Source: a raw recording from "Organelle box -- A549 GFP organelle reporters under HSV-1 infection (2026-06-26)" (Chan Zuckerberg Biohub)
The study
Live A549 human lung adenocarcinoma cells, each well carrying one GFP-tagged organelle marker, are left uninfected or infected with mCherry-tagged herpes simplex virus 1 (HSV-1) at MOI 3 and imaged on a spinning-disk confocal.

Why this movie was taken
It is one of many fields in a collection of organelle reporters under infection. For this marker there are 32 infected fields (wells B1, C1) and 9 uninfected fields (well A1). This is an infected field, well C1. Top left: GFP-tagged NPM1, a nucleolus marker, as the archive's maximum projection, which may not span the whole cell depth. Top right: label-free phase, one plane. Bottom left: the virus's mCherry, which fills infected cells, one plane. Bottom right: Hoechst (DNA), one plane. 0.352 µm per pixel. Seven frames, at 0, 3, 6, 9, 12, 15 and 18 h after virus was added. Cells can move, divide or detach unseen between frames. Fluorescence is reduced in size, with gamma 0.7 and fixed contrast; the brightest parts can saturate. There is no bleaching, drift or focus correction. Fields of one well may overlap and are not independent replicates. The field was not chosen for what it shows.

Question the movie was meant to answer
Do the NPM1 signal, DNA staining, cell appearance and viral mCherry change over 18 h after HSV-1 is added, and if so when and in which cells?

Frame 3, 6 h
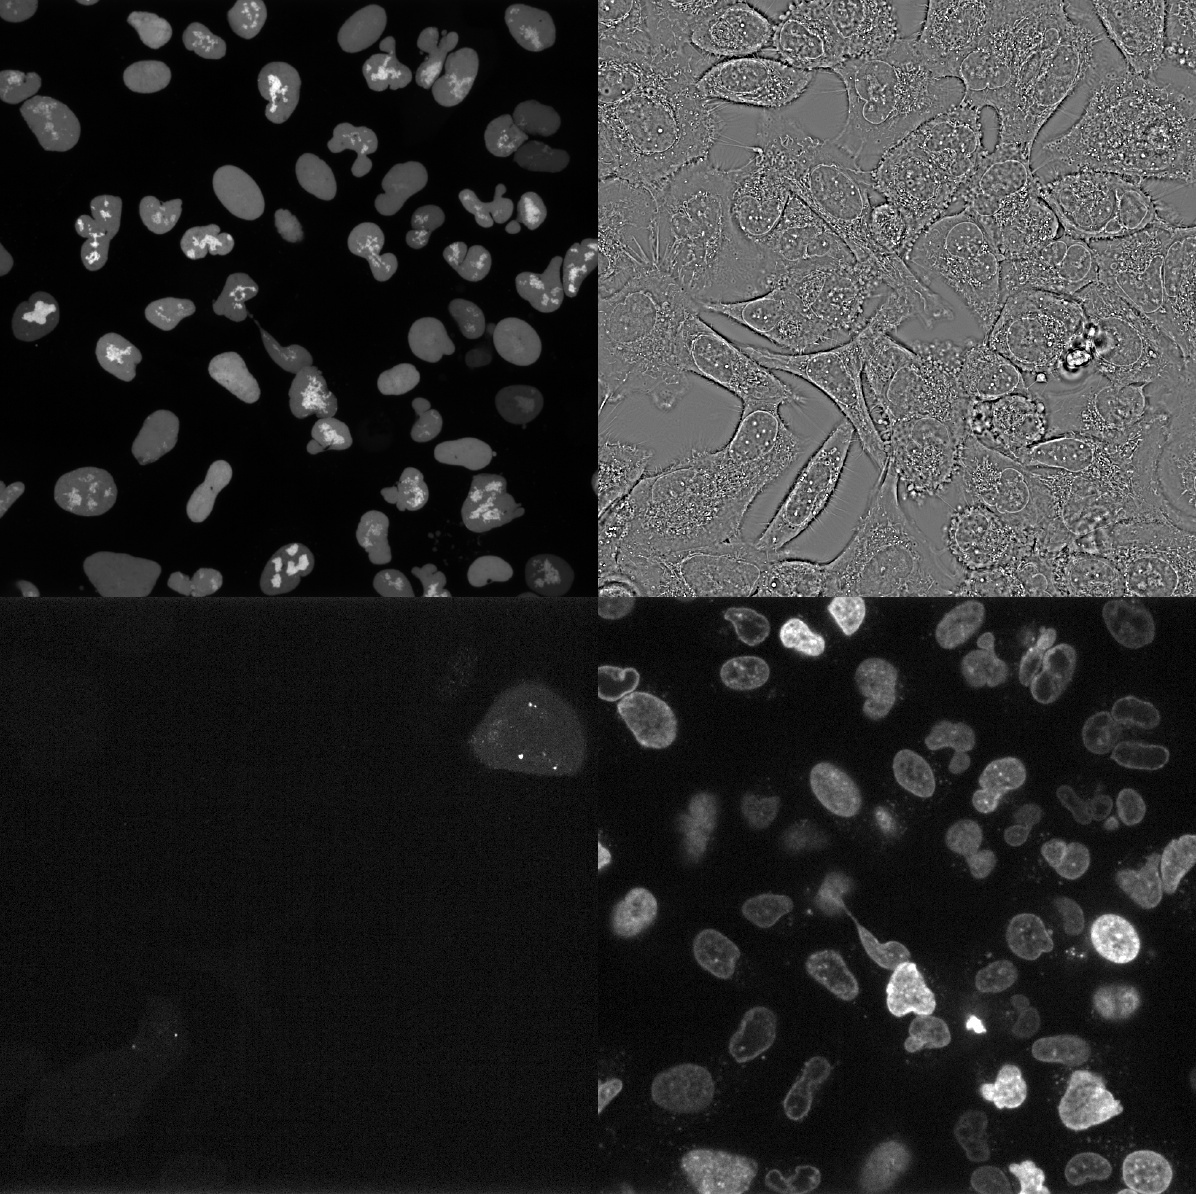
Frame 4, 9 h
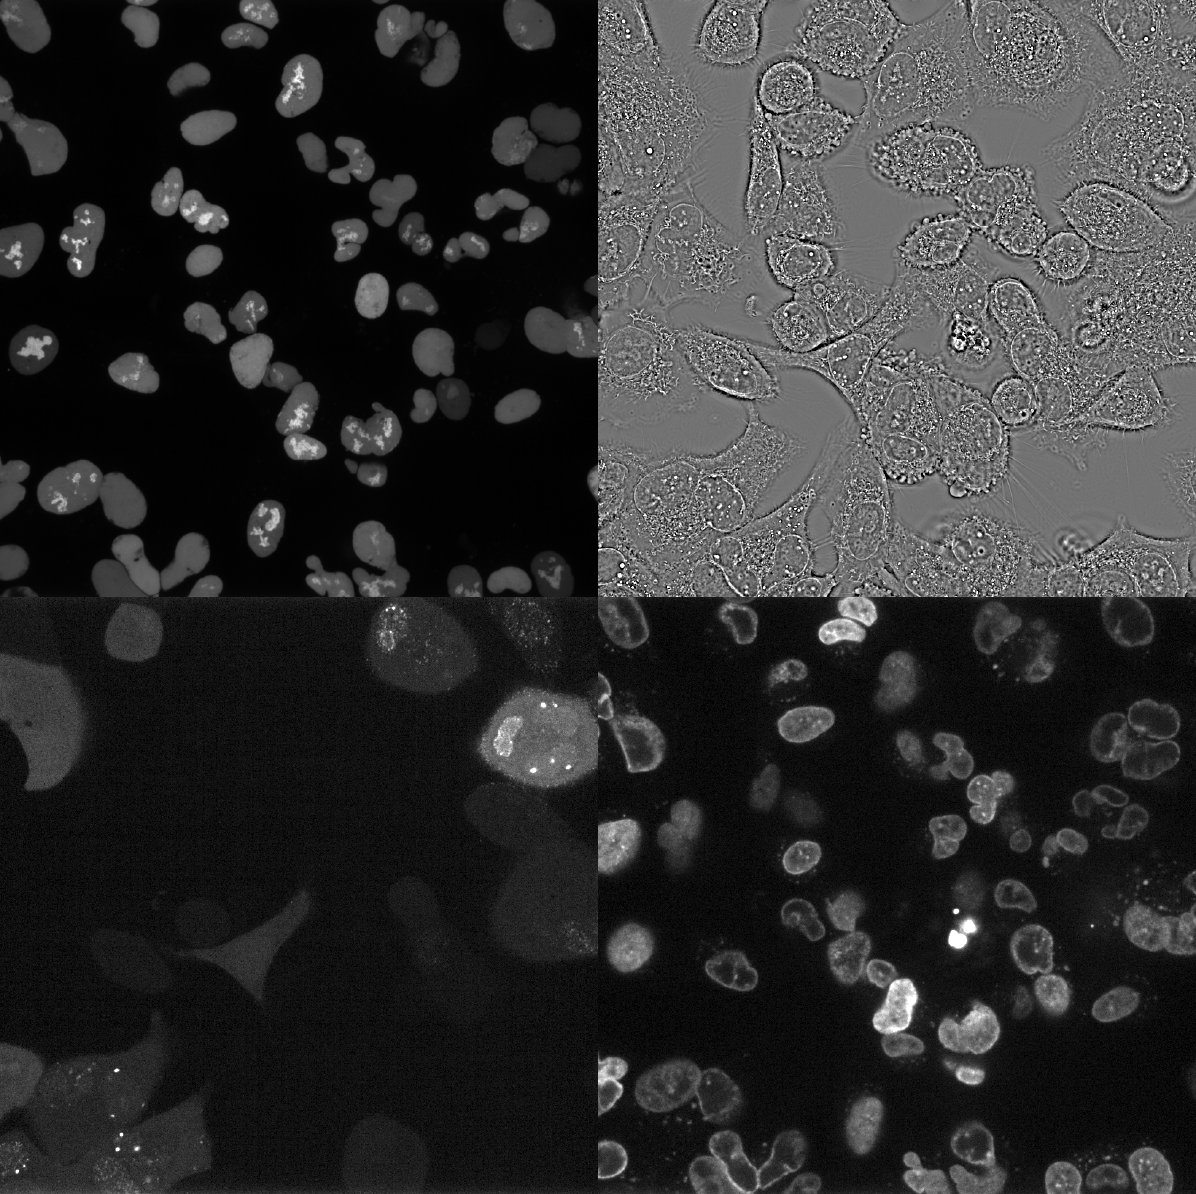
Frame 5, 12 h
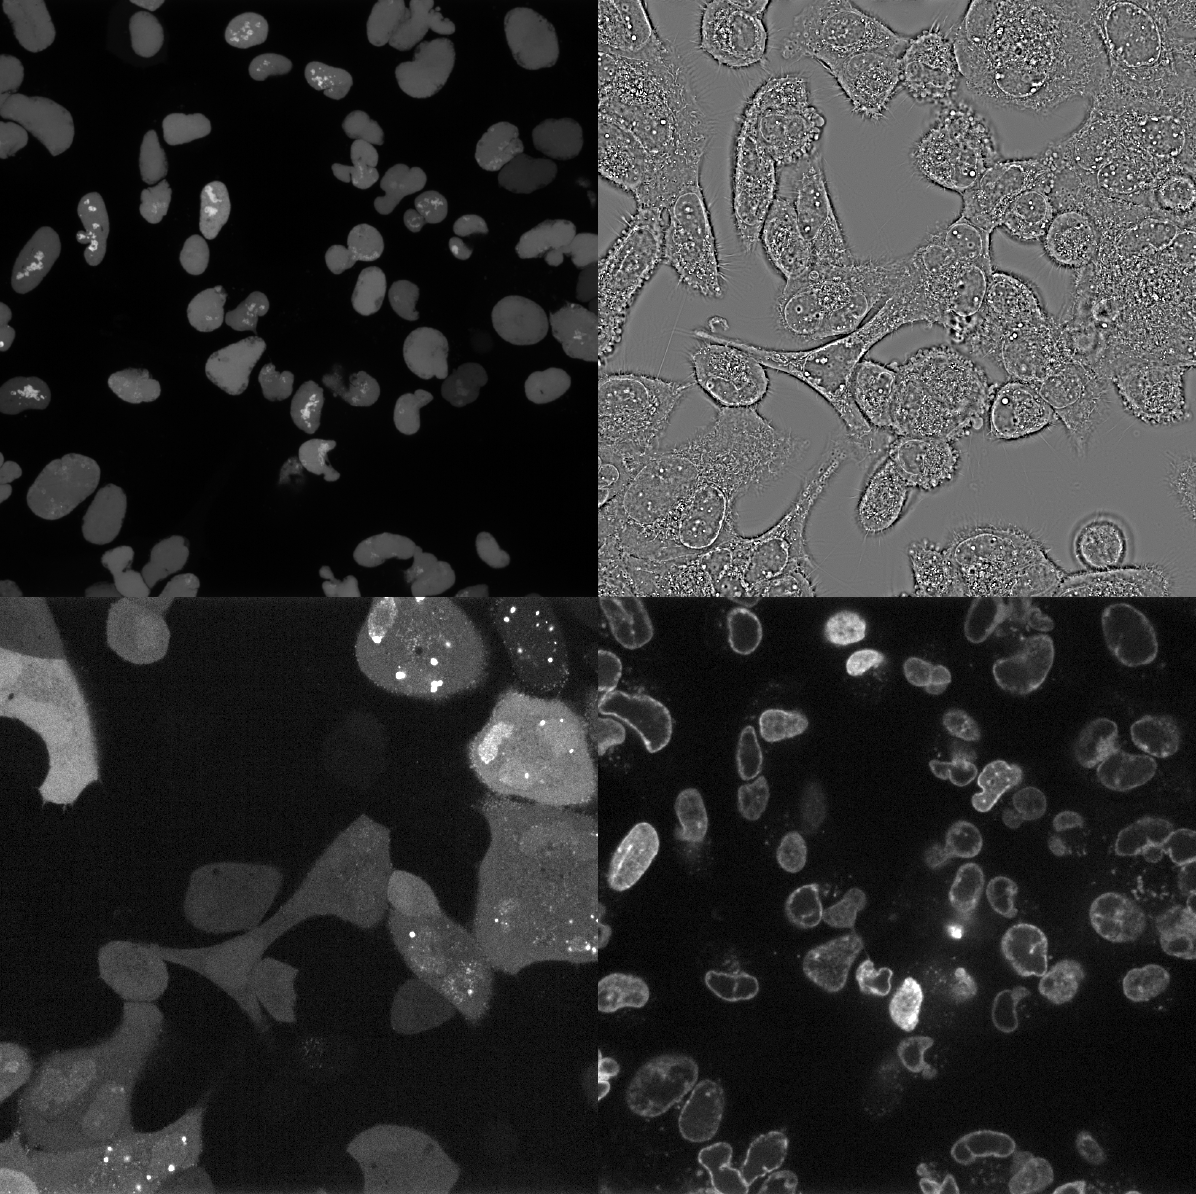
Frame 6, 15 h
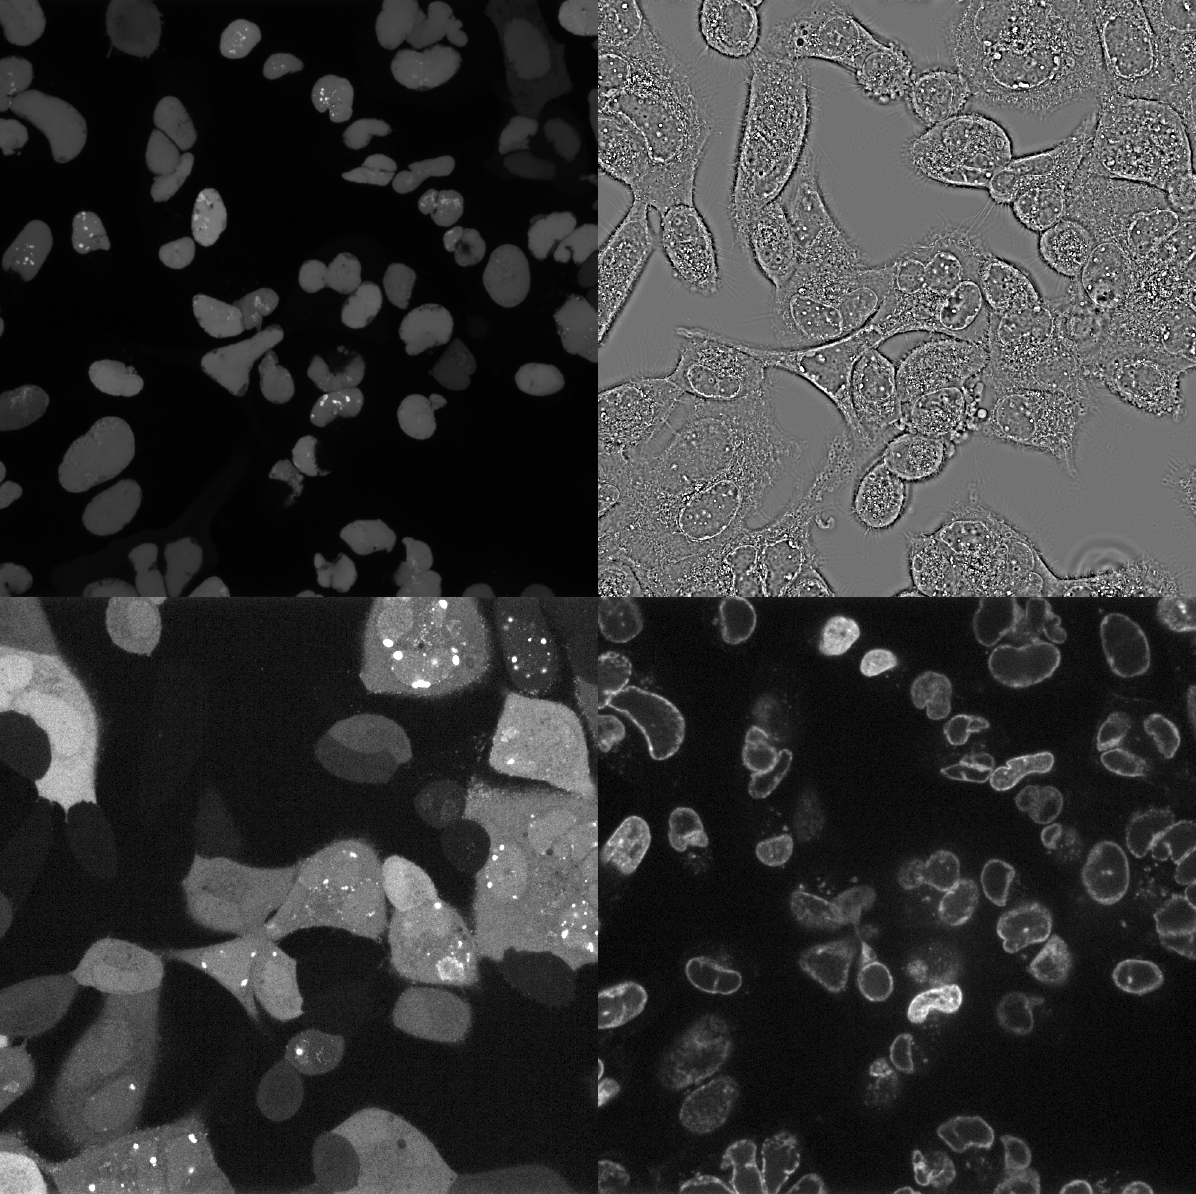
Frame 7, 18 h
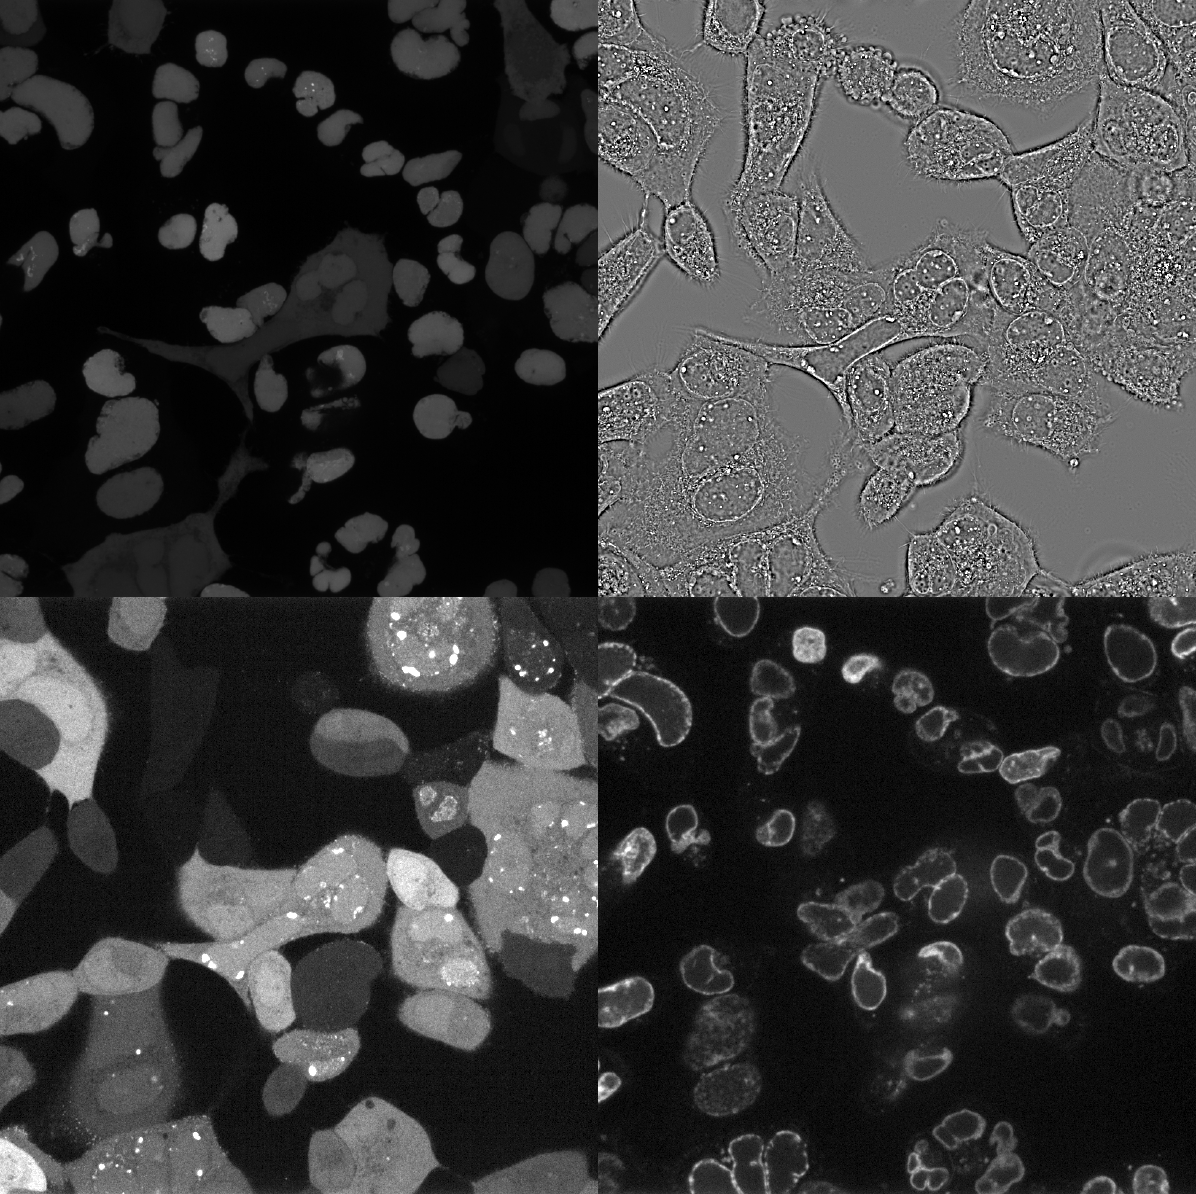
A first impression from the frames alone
A granular nuclear mCherry patch appears at different clock times in different cells and can later disappear. Seen: two upper cells show patches at 9-12 h that largely disappear by 15 h, the lower central cell has one at 15-18 h, and the small cell right of centre has two at 18 h. A faint granular patch at 6 h, near where the upper rounded cell appears, has almost no diffuse cell signal around it. Inference: tagged product may collect in nuclei at a set infection stage and then leave, counted from each cell's own onset. In the upper rounded cell, patch loss coincides with more large foci, but the upper-right cell does not clearly gain foci. The background says only that mCherry fills cells, so the patch is unexplained.

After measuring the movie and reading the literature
Viral red signal briefly fills parts of nuclei
In some herpes-infected lung cells the virus's red tag gathers as a grainy patch inside a nucleus, usually in its DNA-poor part, and the patch blended away in 6 of 9 nuclei that could be followed for about 6 hours or more.

The grainy mCherry patches are real. In the upper-right cell one of three nuclei has granules at 6 h, a patch about 2.6 times the surrounding ring at 9 and 12 h, and 1.1 times at 15 h; the Hoechst rim is visible after the patch has gone. In the upper rounded cell the patch nucleus goes from 2.20 to 0.85 times its sibling between 9 and 15 h. Nuclei in the central and small right cells patch at other clock times. Nothing comparable is present at 0-3 h or in the uninfected field, and patches are seen in all three other infected fields, weakly in one.

Patches do not always disappear. Of nine hand-picked nuclei followed for about 6 h or more, six lost most contrast and three kept some to 18 h. For those six, counted from the first diffuse mCherry in the cell, patches are present at 0 to +6 h and lost by about +6 to +9 h. That supports a stage-linked event only in part. Exit from the nucleus is not shown: in the upper rounded cell nuclear signal rises while its grain fades.

Location is mostly, not always, Hoechst-poor: the pixel correlation is negative in five of seven cells and positive in two. Calling it a replication compartment is inference; no compartment or capsid label was imaged, the construct is unnamed, and there is one plane. Projection cannot make the patch, because mCherry and Hoechst are single slices, but a change of plane cannot be excluded for every nucleus.

The ordinary explanation is strong. Live HSV-1 carrying VP26-mCherry concentrates in chromatin-empty regions that are mostly replication compartment (PMC8673650); capsid protein moves to the nuclear centre and later partly outward (PMC6832731); and tagged VP26 aggregates depending on cell type and stage (PMC3432071), which may account for the rim foci.

What may be new is narrow. In seven of eight multinucleate cells measured, nuclei within one cell outline differ in patch state; in the eighth both patch together. These cells were picked after viewing, and by whole-disc mean only five of seven differ by 1.2 times or more. Whether the patched nucleus is the less advanced one is unclear: NPM1 contrast agrees in four of seven, ties in two and opposes in one. Different infection times before fusion would explain it; fusion was not observed. Two searches found no report. Naming the construct, then z-stacks every 15-20 min with ICP8 or viral DNA labelled, would decide.

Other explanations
1. Defocus or a changed plane makes patches vanish: about 15% as main cause. For: one plane, cells round up and move, upper rounded cell soft at 9 h, no z-stack to test it. Against: Hoechst rims are visible in the same nuclei after loss and siblings in the plane do not change together.

2. Tag-driven aggregates or assemblons: about 35%, not exclusive of the best explanation. For: bright rim foci, and published aggregation of tagged VP26 depending on cell type and stage. Against, for the patch: it mostly fills Hoechst-poor space and can disperse, whereas published aggregates were reported not to be replication compartments.

3. Free mCherry excluded from chromatin: about 10%. For: the record says mCherry fills cells, and many cells show only that. Against: free protein should not be granular or 2-3x above surroundings in one nucleus of a cell.

4. Why siblings differ: separate infection times before fusion, or a late-joining nucleus importing protein already made. Cannot be separated; fusion moments are not seen. A plane that cuts siblings at different depths is a third option, untested.

5. Bleed-through from NPM1-GFP: under 3%. Bright nucleoli at 0-3 h give no mCherry.

Raw-data handling: mCherry and Hoechst are single slices, so projection or averaging cannot create the patch. The nuclear outlines come from projected GFP and can exceed the nucleus in the plane. Three-hour sampling and hand-picked cells can shape the apparent timing.

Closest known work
Nearest: PMC8673650 (opened). HSV-1 VP26-mCherry in live Vero cells with Hoechst, spinning disk, 4, 8 and 12 h: capsids concentrate in chromatin-empty regions, shown separately with ICP8 to be mostly replication compartment; density ratio 2.6, 3.9, 2.8. The Fig 1A caption suggests the same localisation. Differs: separate time points, no loss of patch followed in one nucleus, no sibling nuclei, no NPM1. Left as new: fading followed in single nuclei at 3 h steps in A549, and differences between nuclei of one cell.

PMC6832731 (opened): VP5 moves toward the nuclear centre, later partly back; compartments coalesce. Not the same nucleus followed for VP5.

PMC3432071 (opened): tagged VP26 and nuclear aggregates; capsid protein and ICP8 occupy very similar regions; aggregates resemble assemblons. No appearance-and-dispersal time course in the passages read.

PMC7948757 (opened): cells at one clock time span infection stages. Per cell, other markers.

PMC5755504 (opened; review): capsids accumulate in replication compartments before egress.

Not opened, abstracts only: PMC5671993, onset of gene expression can vary by more than 3 h between cells; PMC3019417, HSV-1 redistributes nucleolar B23/NPM1.

De Oliveira et al. 2008, live imaging of tagged VP26, was seen only as a citation in PMC3432071; a check did not return it. It may already show the live sequence.

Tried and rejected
Automatic census: rejected, because it also flags noise and the bright detector bands, including at 0 h and in uninfected frames.

Event segmentation: nuclei merged or failed in field_B_1_13 and the right-hand group of field_B_1_0; not used. This removes the 0.94 v 1.14 comparison quoted in the first version. Usable rim/interior Hoechst: 0.84 v 1.44-2.04, 1.04 v 2.49 and 0.90 v 1.23 for; 0.72 v 0.44 against (upper rounded, out of focus). Outlines come from projected GFP.

Disc tracks were placed by eye. Invalid ring values not used: upper rounded cell at 12 h (6.5x), one field_B_1_0 sibling at 18 h (12.9x). The printed list was cut off before the later field_B_1_13 rows, so a check is used there; its right nucleus was mis-centred at 12 h and dropped.

NPM1 remnant as a required mark of patch nuclei: rejected. Patch v sibling p98/median is 2.05 v 1.16, 1.29 v 1.09, 1.17 v 1.05 and 1.59 v 1.10 for; 1.09 v 1.09 and 1.10 v 1.09 equal; 1.37 v 1.71 against.

Not run: z-stacks, compartment or capsid labels (not in the data), a blind count of infected cells with no patch, and a null comparison of siblings in cells without patches.

